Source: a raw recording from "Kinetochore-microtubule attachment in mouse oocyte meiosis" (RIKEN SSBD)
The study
The authors ask how the stability of kinetochore-microtubule attachments is regulated in space and time during meiosis I in mouse oocytes, including how it relates to the stretching of bivalents (paired homologous chromosomes).

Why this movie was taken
It is one of several similar recordings of oocytes expressing two kinetochore markers; the folder name says the first 5 h of meiosis I. Left: confocal fluorescence, with Hec1-mEGFP (outer kinetochore) in green and tdTomato-CENP-C (inner kinetochore) in magenta. Right: transmitted light, middle plane only. The file name also contains "Nuf", which the record does not explain. No drug or other treatment is stated. Fluorescence is a maximum projection of 17 planes 1.5 µm apart, so depth is lost and objects at different heights can overlap. Scale 0.060 µm per original pixel, field 27 µm. There are 15 frames, about 19.5 min apart, from 0 to 272.7 min; 6 are missing and black. Time zero is the first frame, whose stage is not recorded. Whole-field jumps are probably re-centring. Images are smoothed, gamma 0.8, with fixed contrast per channel for this movie; a weak channel may show mostly background. Bleaching is uncorrected.
Question the movie was meant to answer (inferred from the markers and file name): how are the inner and outer kinetochore markers distributed, and how do their positions relative to each other change, if at all, over this period?

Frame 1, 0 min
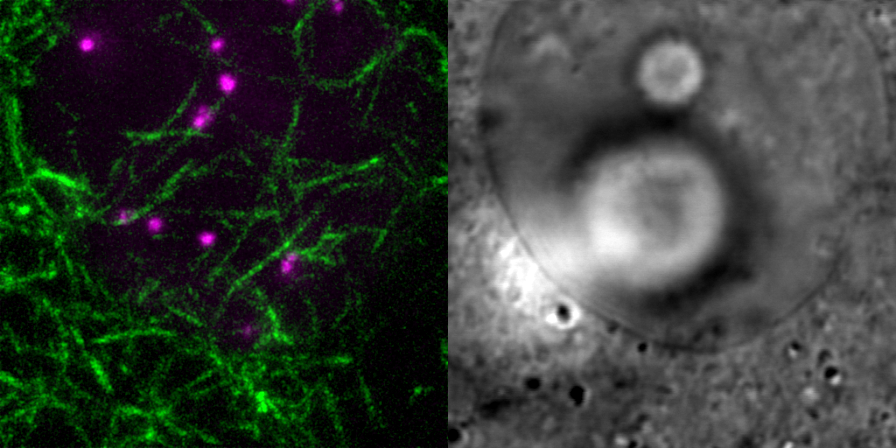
The oocyte is still in prophase arrest: transmitted light shows an intact nucleus (germinal vesicle) about 25 µm wide, bounded by a sharp envelope and holding one large and one small nucleolus. After this envelope breaks down, mouse oocytes normally build a spindle without centrosomes, over hours. Its microtubules must capture 20 bivalents, pulling homologous kinetochores apart and stretching each bivalent between opposite poles. CENP-C sits on centromeric chromatin; Hec1, in the NDC80 complex with Nuf2, is the outer, microtubule-binding component. The movie can therefore test when Hec1 joins CENP-C, and whether their positions then change with attachment and tension.

For now the two are separate. CENP-C already marks centromeres as about ten spots in the nuclear area, several overlying or beside the nucleoli, where mouse centromeres often gather; fewer spots than the expected 40 kinetochores suggests clustering or centromeres outside the field. Hec1 instead decorates cytoplasmic filaments, probably interphase microtubules bound by excess expressed protein, perhaps with co-expressed Nuf2 if that is what "Nuf" means. Filaments crossing the nucleus probably lie above or below it in the projection. The few spot–filament overlaps are therefore not evidence of attachment, and no Hec1 focus clearly matches CENP-C, consistent with the envelope keeping Hec1 out.

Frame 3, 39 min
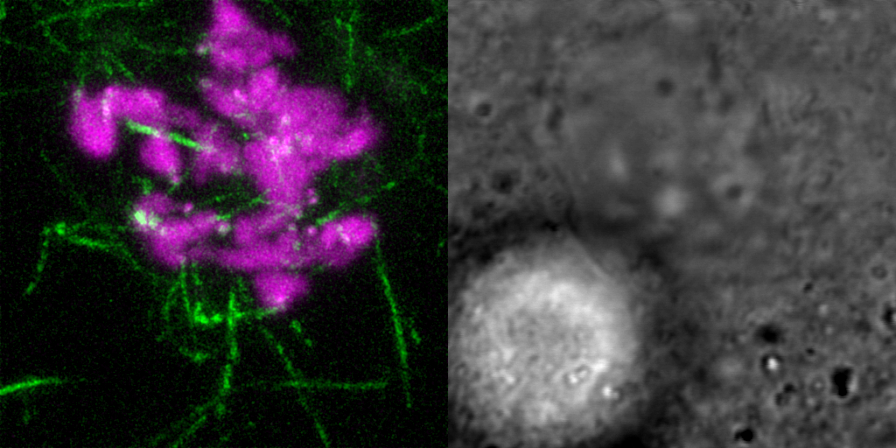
The oocyte has left prophase arrest: the sharp, continuous nuclear envelope is gone, with at most a short stretch of its outline left, and the nucleoli have disappeared. Breakdown occurred within this 39 min gap. The chromosome region is still smoother than the surrounding cytoplasm, so organelles have not filled it. A large round body lies beside the chromosomes. Its glow was already just outside the envelope at 0 min, on the same side, so it is a cytoplasmic inclusion, probably an oil droplet left by injection, and not a residual nucleolus.

CENP-C no longer marks only discrete centromeres but coats whole, thick, condensed bivalents, gathered in an irregular mass about 18 µm across, and its total signal has risen almost fourfold. Probably excess tdTomato-CENP-C, admitted from the cytoplasm or given higher chromatin affinity by CDK1 activity, now binds along the arms. This masks most centromeres.

Hec1 now reaches the chromosomes as small foci, which suggests the outer kinetochore is starting to assemble. Some could instead be filaments crossing in projection, and the brightest patch, over 1 µm wide at the edge of the mass, is large for one kinetochore and may be a cluster or a microtubule-organising centre. The Hec1-decorated filaments are sparser, and a few run among the bivalents. There is no bipolar array and no alignment, so stable attachment or stretching is not yet evident.

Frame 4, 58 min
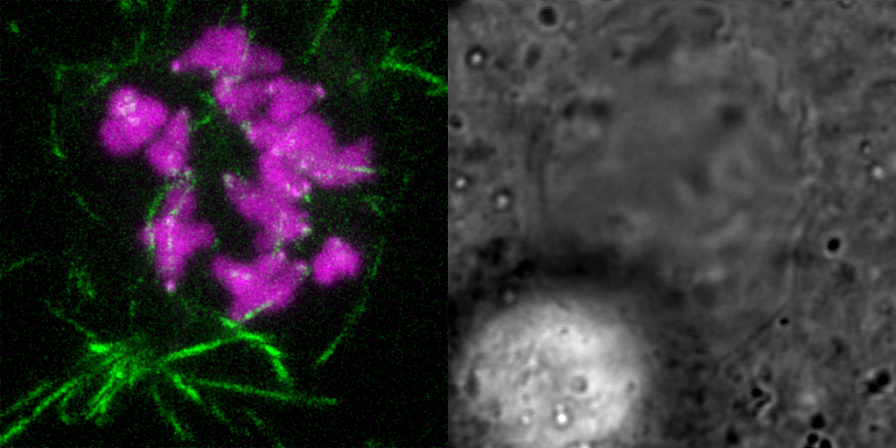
The bivalents are condensing and separating from one another, while the oocyte begins reorganising its microtubules. The CENP-C-coated mass has resolved into more compact, partly separate bodies around an irregular chromatin-free gap. This could be an early step toward the ring-like prometaphase belt described in mouse oocytes, but no bipolar spindle is visible yet.

Several bivalents now taper to tips with a brighter CENP-C spot, some with a Hec1 focus on or beside it. This fits centromeres at the ends of telocentric mouse chromosomes, with outer kinetochores assembling there. Early pulling could sharpen the tips, but without clear opposing pairs they do not show biorientation or stretching.

Many Hec1-decorated filaments beside the chromosomes now radiate from one focus, probably an acentriolar microtubule-organising centre. One arm approaches a bivalent, and a few curved filaments run alongside others, though projection leaves contact unproven.

The chromosomes sit in a smooth, organelle-poor region edged by faint wrinkled lines, probably remnants of the nuclear envelope or membranes associated with it. The former nuclear space therefore still keeps organelles out, while some filaments already lie over the bivalents. The round body, probably an oil droplet, persists above or below the aster.

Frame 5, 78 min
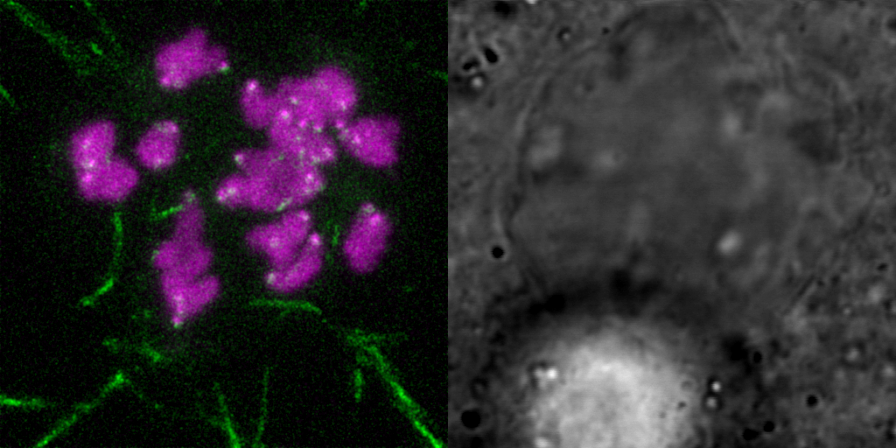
The bivalents are becoming separate, compact units, and their outer kinetochores are clearer: more Hec1 foci now sit on or beside bright CENP-C spots at bivalent tips. One curved bivalent and a small oval one each carry such spots at both ends, about 2-3.5 µm apart, probably the homologous centromeres. Their axes point in different directions, so this probably reflects bivalent shape and condensation rather than stretching by a shared spindle.

The microtubule focus seen earlier has dispersed or moved out of the imaged volume, leaving scattered Hec1-decorated filaments mostly outside the chromosome region. One short filament ends near a tapered bivalent's tip, a possible early contact that projection cannot prove.

Transmitted light still shows a wrinkled boundary around smooth, organelle-poor material, perhaps envelope remnants or associated membranes. The envelope may have become permeable without its remnants fully dispersing, which could still hinder microtubule access.

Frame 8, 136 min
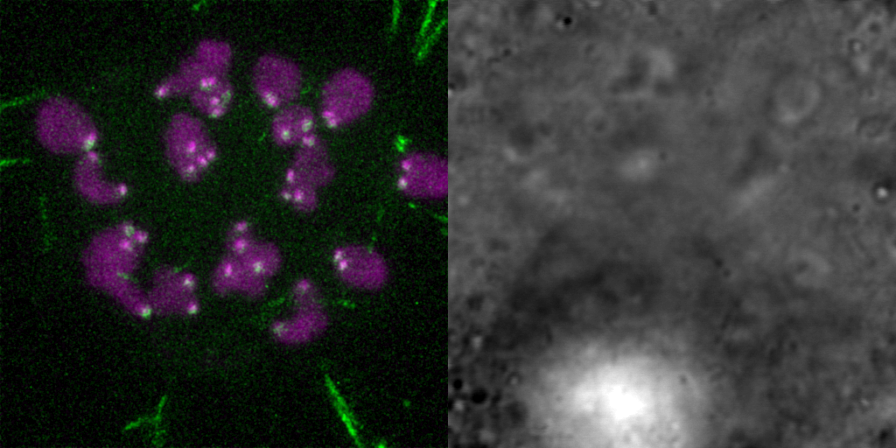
The bivalents have spread out from their central cluster into a loose, open ring around a largely chromatin-free interior, resembling the prometaphase belt. In many, the centromere-bearing end faces inward and the arms outward. In other mouse oocytes, chromosomes reach this belt by moving over the surface of a spherical spindle toward the rim of its future equator (PMC12457643). Here the interior holds a faint Hec1 haze but almost no Hec1-decorated filaments, so that cause is only a guess; spindle microtubules may carry too little Hec1 to be resolved.

Outer kinetochores are further assembled: Hec1 now marks most CENP-C spots. Each focus sits about 0.15 µm from its CENP-C spot, and always to the same side whichever way the bivalent points, so this offset is a shift between the two imaging channels and not kinetochore structure. CENP-C has dimmed along the arms while centromeres stand out, suggesting loss from chromatin or centromeric retention; uniform bleaching alone would not raise that contrast.

Paired spots often lie only about 1 µm apart at one bivalent end, arguing against biorientation or stretching. The wrinkled boundary is no longer visible, so the envelope remnants have probably dispersed or left the focal plane.

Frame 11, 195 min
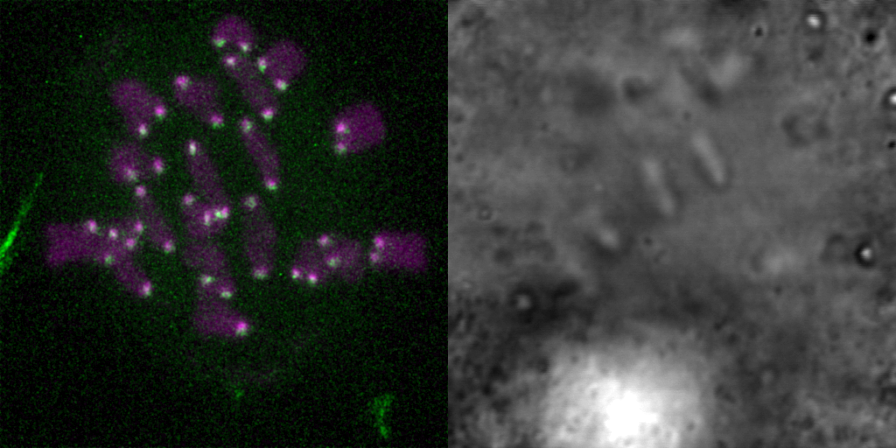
The bivalents now behave as though a bipolar spindle is pulling on them: many have become slender rods with one CENP-C-marked centromere at each end. The clearest pairs lie about 4 µm apart, against often 1 µm at 136 min, and share roughly one axis. This supports biorientation and stretching, probably by opposing kinetochore-microtubule pulling. Individual spindle microtubules are not resolved, but a faint Hec1 haze around the bivalents is now an oval of about 22 by 17 µm whose long axis roughly follows theirs, as a weakly labelled spindle, or soluble Hec1 in the space it clears of organelles, would.

Tension is uneven. Several outlying bivalents remain rounded or blocky, arms outward, with centromeres only 1-1.5 µm apart facing the group; they may be poorly or laterally attached. The bivalents remain scattered along the shared axis, so they have not congressed into a metaphase plate.

Hec1 marks nearly all centromeres, while CENP-C has dimmed further along the arms. The Hec1 offset is still the same channel shift as at 136 min; once it is cancelled by comparing the two ends of each stretched bivalent, Hec1 shows no measurable poleward displacement.

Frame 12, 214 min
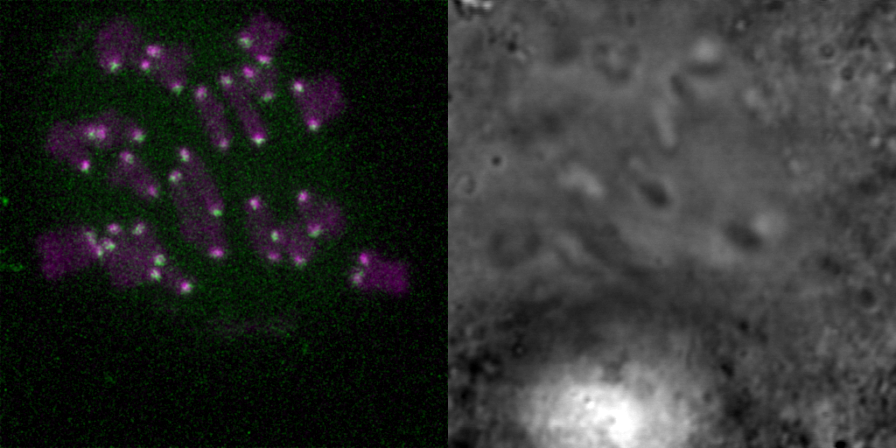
The oocyte appears to be holding the bipolar tension it had established, while bivalents are still rearranging rather than forming a plate. Several bivalents remain slender along roughly the same shared axis, with end centromeres about 3-4 µm apart, much as at 195 min. The two lying side by side near the centre may span up to 5 µm, but overlap makes their pairing uncertain. Homologues are not separating, so chiasmata and arm cohesion probably resist the pull.

The centromeres are spread along that axis as widely as at 195 min, so congression has not measurably begun. Attachment remains uneven: the far outlying bivalent still holds its centromeres about 1 µm apart, arms outward, while another peripheral one spans about 2.5 µm and may be coming under tension.

Hec1 persists at nearly all centromeres, so outer kinetochores remain in place. Apart from the constant channel shift, it does not point outward at both ends, giving no clear evidence of stretching within kinetochores.

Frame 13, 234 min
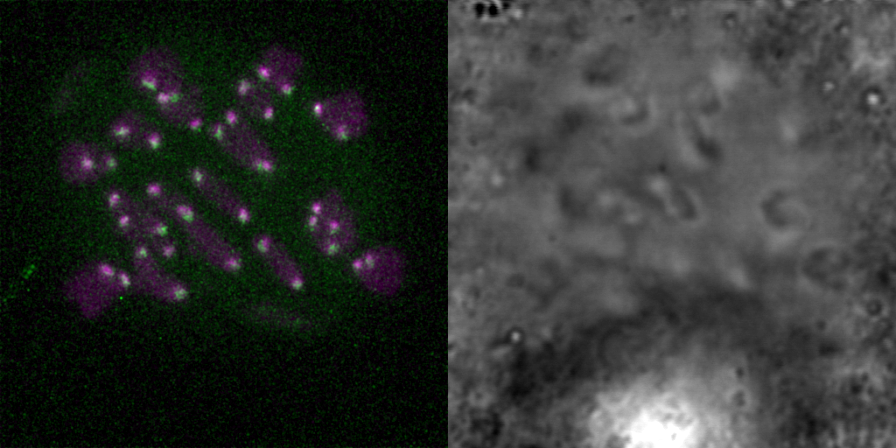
The oocyte is maintaining tension on its bioriented bivalents while the axis of pull turns. The clearest slender bivalents still hold end centromeres about 3-4 µm apart, but their common axis has swung roughly 15° within the imaging plane. The oval Hec1 haze around them has turned the same way, as have two faint patches in the CENP-C channel that lie at opposite ends of this axis, about 19 µm apart, probably near the spindle poles. This suggests that the spindle turned as one body and carried its bivalents. The oil droplet's bearing from the bivalents shifted the same way too, by about half as much, so rotation of the whole oocyte may contribute.

Several slender bivalents now lie side by side, but centromeres are spread along the axis as widely as before, so there is still no plate. Attachment is still uneven. The far outlying bivalent has come closer to its neighbours but keeps its centromeres less than 1 µm apart, so it may be moving without biorientation. The peripheral bivalent previously thought to be gaining tension now spans about 2 µm, so that reading is unsupported.

Hec1 stays beside nearly every CENP-C focus, with no measurable outward displacement at both ends.

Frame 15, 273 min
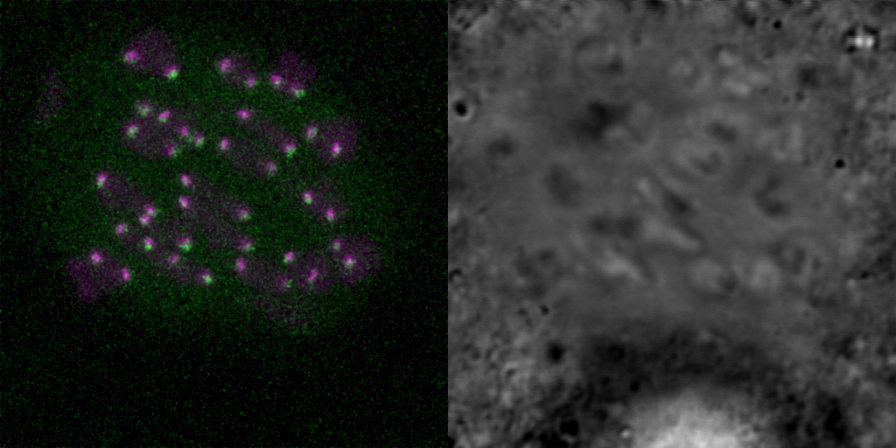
The oocyte is extending bipolar tension to more of its bivalents, including peripheral ones, but has not yet aligned them. The slender central bivalents still hold their end centromeres about 3-4.5 µm apart, and their shared axis has turned roughly another 15° in the same direction. Many peripheral pairs now lie nearly parallel to it, and two thought to be outliers have apparently widened, from about 1.2 to 2 µm and from 1.4 to 2.7 µm. This suggests progressive biorientation, although the 39 min gap makes their identities uncertain. The far outlier remains rounded, its likely centromeres only about 1.3 µm apart.

About 40 CENP-C foci are now distinguishable, matching two per bivalent for 20 bivalents, as expected if sister kinetochores act together and homologues remain joined. Centromeres remain spread along the axis about as widely as at 195 min, so no plate has formed, and anaphase has not begun.

Hec1 remains beside nearly all CENP-C foci, still with the constant channel shift. With that shift cancelled, Hec1 now lies on average nearly 0.1 µm poleward of CENP-C on the stretched bivalents, where none was measurable before. This may be the first stretching within kinetochores, but it is close to the resolution limit and rests on few pairs in one frame. The stretching between homologous centromeres is the secure result.

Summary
The oocyte went from prophase arrest to bipolar tension on most of its bivalents, without forming a metaphase plate. At 0 min the intact nuclear envelope separated CENP-C-marked centromeres from Hec1 on cytoplasmic filaments, probably microtubules. By 39 min the envelope had broken down and Hec1 foci were appearing on the chromosomes, suggesting outer kinetochore assembly, while the former nuclear space stayed organelle-poor. Bivalents individualised by 58-78 min. By 136 min they had spread into a loose ring, many with centromeres facing inward, often only about 1 µm apart. By 195 min many were slender rods with one centromere at each end, about 4 µm apart along a shared axis. This indicates biorientation: opposing microtubules pull homologous kinetochores while chiasmata and arm cohesion probably resist. From 214 to 273 min the central bivalents stayed stretched and more peripheral ones aligned with the axis, though attachment remained uneven and the spread along the axis did not shrink. Spindle fibres were never resolved, though an oval Hec1 haze roughly followed the stretch axis from 195 min. Homologues did not separate.

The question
The movie answers this partly. The distribution is clear: CENP-C marks centromeres throughout, while Hec1 is cytoplasmic at 0 min, appears as chromosomal foci from 39 min, sits beside most centromeres at 136 min and nearly all from 195 min. The distance between homologous centromeres clearly grows between 136 and 195 min, but missing frames hide how. Within each kinetochore, Hec1 lies about 0.15 µm to the same side of CENP-C at every stage from 136 min, whatever the bivalent's direction, and the same shift appears in sister oocytes, so it is channel misregistration. With that shift cancelled between the two ends of each bivalent, Hec1 shows no poleward displacement from 195 to 234 min and a small one, under 0.1 µm, at 273 min. That last result is a hint of kinetochore stretching, not proof; sister recordings show little or none. Projection, and CENP-C coating the arms at 39-78 min, further limit measurement.

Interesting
1. CENP-C coats whole bivalents after envelope breakdown, then fades about fivefold from the arms by 273 min, while the excess at centromeres stays nearly constant. Sister oocytes show the same coating and fading. Excess protein may bind chromatin transiently, with centromeric CENP-C more stably held. Uniform bleaching alone would dim both, so it cannot explain the pattern, but the cause is uncertain. Lower expression, endogenous CENP-C staining and photobleaching recovery would test it.

2. Hec1-decorated filaments, abundant at 0 min and focused into an aster at 58 min, are nearly gone by 214 min. A faint Hec1 haze fills the chromosome region well before that, is clear by 136 min, and from 195 min is an oval of about 22 by 17 µm roughly along the stretch axis. In a sister oocyte about 5 h into meiosis I an oval haze also surrounds the bivalents. It is probably a weakly labelled spindle, but soluble protein in the organelle-free spindle zone would look alike. Imaging a tubulin marker, with brief nocodazole treatment, would distinguish them.

3. Stretched bivalents turn together by roughly 30° between 214 and 273 min, before a plate forms. The Hec1 haze and two faint patches in the CENP-C channel at opposite ends of the axis, perhaps near the poles, turn the same way, so the spindle probably turned as one body. The oil droplet's bearing shifts about 15° in the same direction, so whole-oocyte rotation may contribute. Tracking the spindle against cortical landmarks would decide.

